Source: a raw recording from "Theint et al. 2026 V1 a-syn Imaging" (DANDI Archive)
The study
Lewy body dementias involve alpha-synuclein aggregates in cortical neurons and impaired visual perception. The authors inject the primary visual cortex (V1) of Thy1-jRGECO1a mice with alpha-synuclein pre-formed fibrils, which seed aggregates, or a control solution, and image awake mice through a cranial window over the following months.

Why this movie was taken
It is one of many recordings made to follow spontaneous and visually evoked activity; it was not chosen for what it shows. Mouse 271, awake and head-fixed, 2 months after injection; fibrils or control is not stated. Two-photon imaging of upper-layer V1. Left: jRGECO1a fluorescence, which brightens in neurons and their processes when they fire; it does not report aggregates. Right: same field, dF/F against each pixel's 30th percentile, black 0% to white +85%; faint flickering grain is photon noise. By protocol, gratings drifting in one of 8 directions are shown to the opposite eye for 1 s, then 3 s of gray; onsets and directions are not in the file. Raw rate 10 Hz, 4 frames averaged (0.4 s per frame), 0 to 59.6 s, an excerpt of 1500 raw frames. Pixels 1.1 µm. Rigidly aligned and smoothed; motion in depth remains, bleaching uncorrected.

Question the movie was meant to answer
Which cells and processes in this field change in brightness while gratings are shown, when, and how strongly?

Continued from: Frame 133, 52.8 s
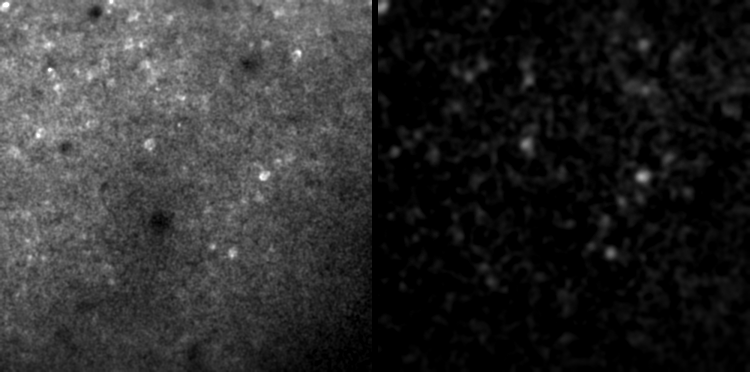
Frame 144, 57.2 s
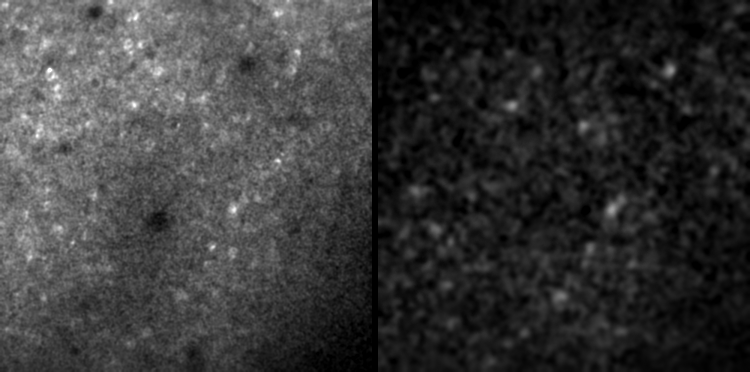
The network answers another grating at 53.2-53.6 s, sinks into a trough and a sparse phase, then rises together again by 57.2 s. At 53.6 s the felt brightens modestly while left-side, central and upper cells become active. An upper-left soma at nearly 50% responded at 6.0, 21.2-22.0 and 37.6 s too, every 16 s, so it probably prefers an orientation rather than one direction. The strongest soma of 52.8 s falls to baseline at the same time. It has been silent in every grating-timed response, so suppression by the grating is likelier than a depth shift; it regains weak dF/F by 56.0 s.

At 54.4-54.8 s nearly the whole field is evenly dimmed by about 10%, without altered outlines. From 55.2 to 56.4 s a left-side soma strengthens in place, consistent with repeated spiking. Right of centre, neighbouring somata take turns.

At 57.2 s the neuropil lifts broadly, about 9% and including the lower half, but individual cells stay modest. This is the fifteenth cycle on the same 4.0 s spacing, so the shared input is very probably a grating.

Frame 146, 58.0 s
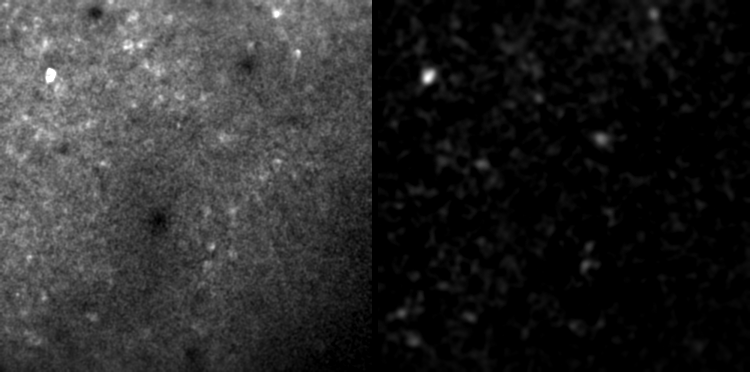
One upper-left neuron becomes strongly active just as the shared lift dies away. Its soma is already a crisp ring at 57.2 and 57.6 s with modest dF/F, then by 58.0 s it fills in and becomes by far the strongest cell. Because the cell body was in view beforehand, a burst of spikes with rapid calcium entry is the likeliest cause. The same cell fired at 25.6-26.0 s, 32 s earlier, so this is probably its response to the same grating.

The neuropil falls in two steps, most completely in the lower right, so the lift was brief, as a 1 s grating would produce. The strongest cell of 57.2 s, right of centre, loses its signal within one frame, as a short burst can with this fast sensor. A soma above it rises at 57.6 s and weakens slowly, while one further down reaches about 70% and fades faster. These two are the pair that led at 9.6, 25.6 and 41.6 s, so the cortex has now called on them at all four 16 s intervals, with smaller responses this time than at 9.6 s.

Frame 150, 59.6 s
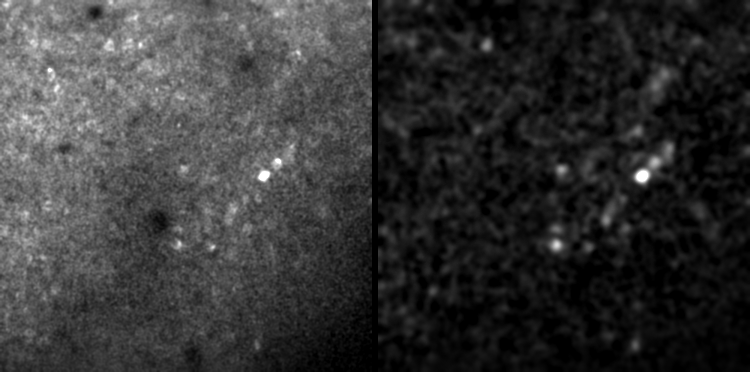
One neuron right of centre carries a sustained bout of activity while the felt around it stays only slightly raised. Its soma, at baseline through the response at 57.2-58.0 s, brightens at 58.4 s, exceeds the dF/F range by 58.8 s and remains strong to the end. Holding its place that long fits repeated spiking better than a single decaying transient. It starts just after a grating would end, like its bouts at 6.4, 18.8, 22.4 and 26.4 s, so offset or release from suppression is a good guess. An upper-left-of-centre soma that also appears at 58.4 s weakens through 58.8 s and is nearly gone by 59.2 s, as expected after a short burst.

At 59.6 s an adjoining soma and faint oblique streaks on either side join the active cell, perhaps as its dendrite or neighbouring processes. The upper-edge cell falls silent.

The neuron that burst at 58.0 s is a crisp ring again 0.4 s later with about a fifth of its signal, which is the decay expected in this mouse line. The recording thus ends in the gray pause, with cells that prefer it firing after those driven by the grating.

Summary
Upper-layer V1 neurons fire in small, changing subsets within a felt of axons and dendrites. Spikes admit calcium, which brightens jRGECO1a in each soma, while the felt pools many processes. Beneath the apparent turnover runs a 4.0 s cycle: a new set of somata is recruited from 1.2, 5.2, 9.2 s and so on to 57.2 s, fifteen times, each for about 1 s. The felt lifts with many of these, most at 5.2 s (about 18%), then at 9.2, 17.2, 37.2 and 57.2 s; lifts at 6.4, 26.4 and 30.8 s come later in the cycle. Other somata do the opposite and fire in the gray pauses. Sets recruited 32 s apart resemble one another, so eight gratings probably ran in a fixed order. Even, field-wide dips of about 10-14% at 11.6, 23.2, 38.8, 50.8-51.2 and 54.8 s left cell outlines unchanged. Rapid losses of signal mostly fit the 110-180 ms half-decay of this line (PMC6181368), so large movement in depth need not be invoked, though small shifts cannot be excluded. Nothing here bears on alpha-synuclein.

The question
The movie answers this in large part. About 30 of 467 bright soma-sized sites rise reliably 1.6-2.0 s into each 4 s cycle and about 20 fall, where two or three would by chance. Some 11-32 sites brighten by more than 30% in each response, the strongest by 80-120% (9.2-9.6, 25.6, 37.2, 41.6 s), while the felt changes by a few percent up to 18%. All seven pairs of responses 32 s apart are among the nine most alike. The cycle and the 32 s repeat also appear in this mouse a month later, but not in a black-screen recording from another mouse. Onset times can thus be inferred to about one frame. The directions cannot, because the log is missing. Discrete processes are rarely distinct (1.6, 59.6 s), and amplitudes late in the movie are lowered by a slow decline of about 8%.

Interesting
First, tuning is visible without a log. A soma right of and below centre responds strongly only at 5.2 and 37.2 s, as a direction-selective cell would. Two others respond at 9.2-9.6, 25.6, 41.6 and 57.6 s, and an upper-left soma at 6.0, 21.6, 37.6 and 53.6 s, every 16 s, as orientation-selective cells would if directions stepped by 45 degrees. I am confident of the 32 s repeat, moderately of the 16 s one. Stimulus logs and the rest of the recording would test it.

Second, some neurons prefer the pause. A soma right of centre sits near baseline 1.6-2.0 s into all fifteen cycles and then exceeds 40% in eight of them (such as 6.4, 18.8, 26.4, 58.8 s); a central soma behaves alike, and a lower-edge soma fires as gratings end (14.4, 22.4, 34.4, 46.4 s). Suppression by gratings or an offset response could explain this; a small grating-locked shift in depth is less likely. Varying grating duration, with volumetric imaging, would separate them.

Third, the even dips fall 1.6-2.4 s after a recruitment begins. Blood-volume absorption after the response, altered light collection or a drop in shared firing are possible, with low confidence. A calcium-insensitive reference fluorophore, with pupil and running records, could separate them.

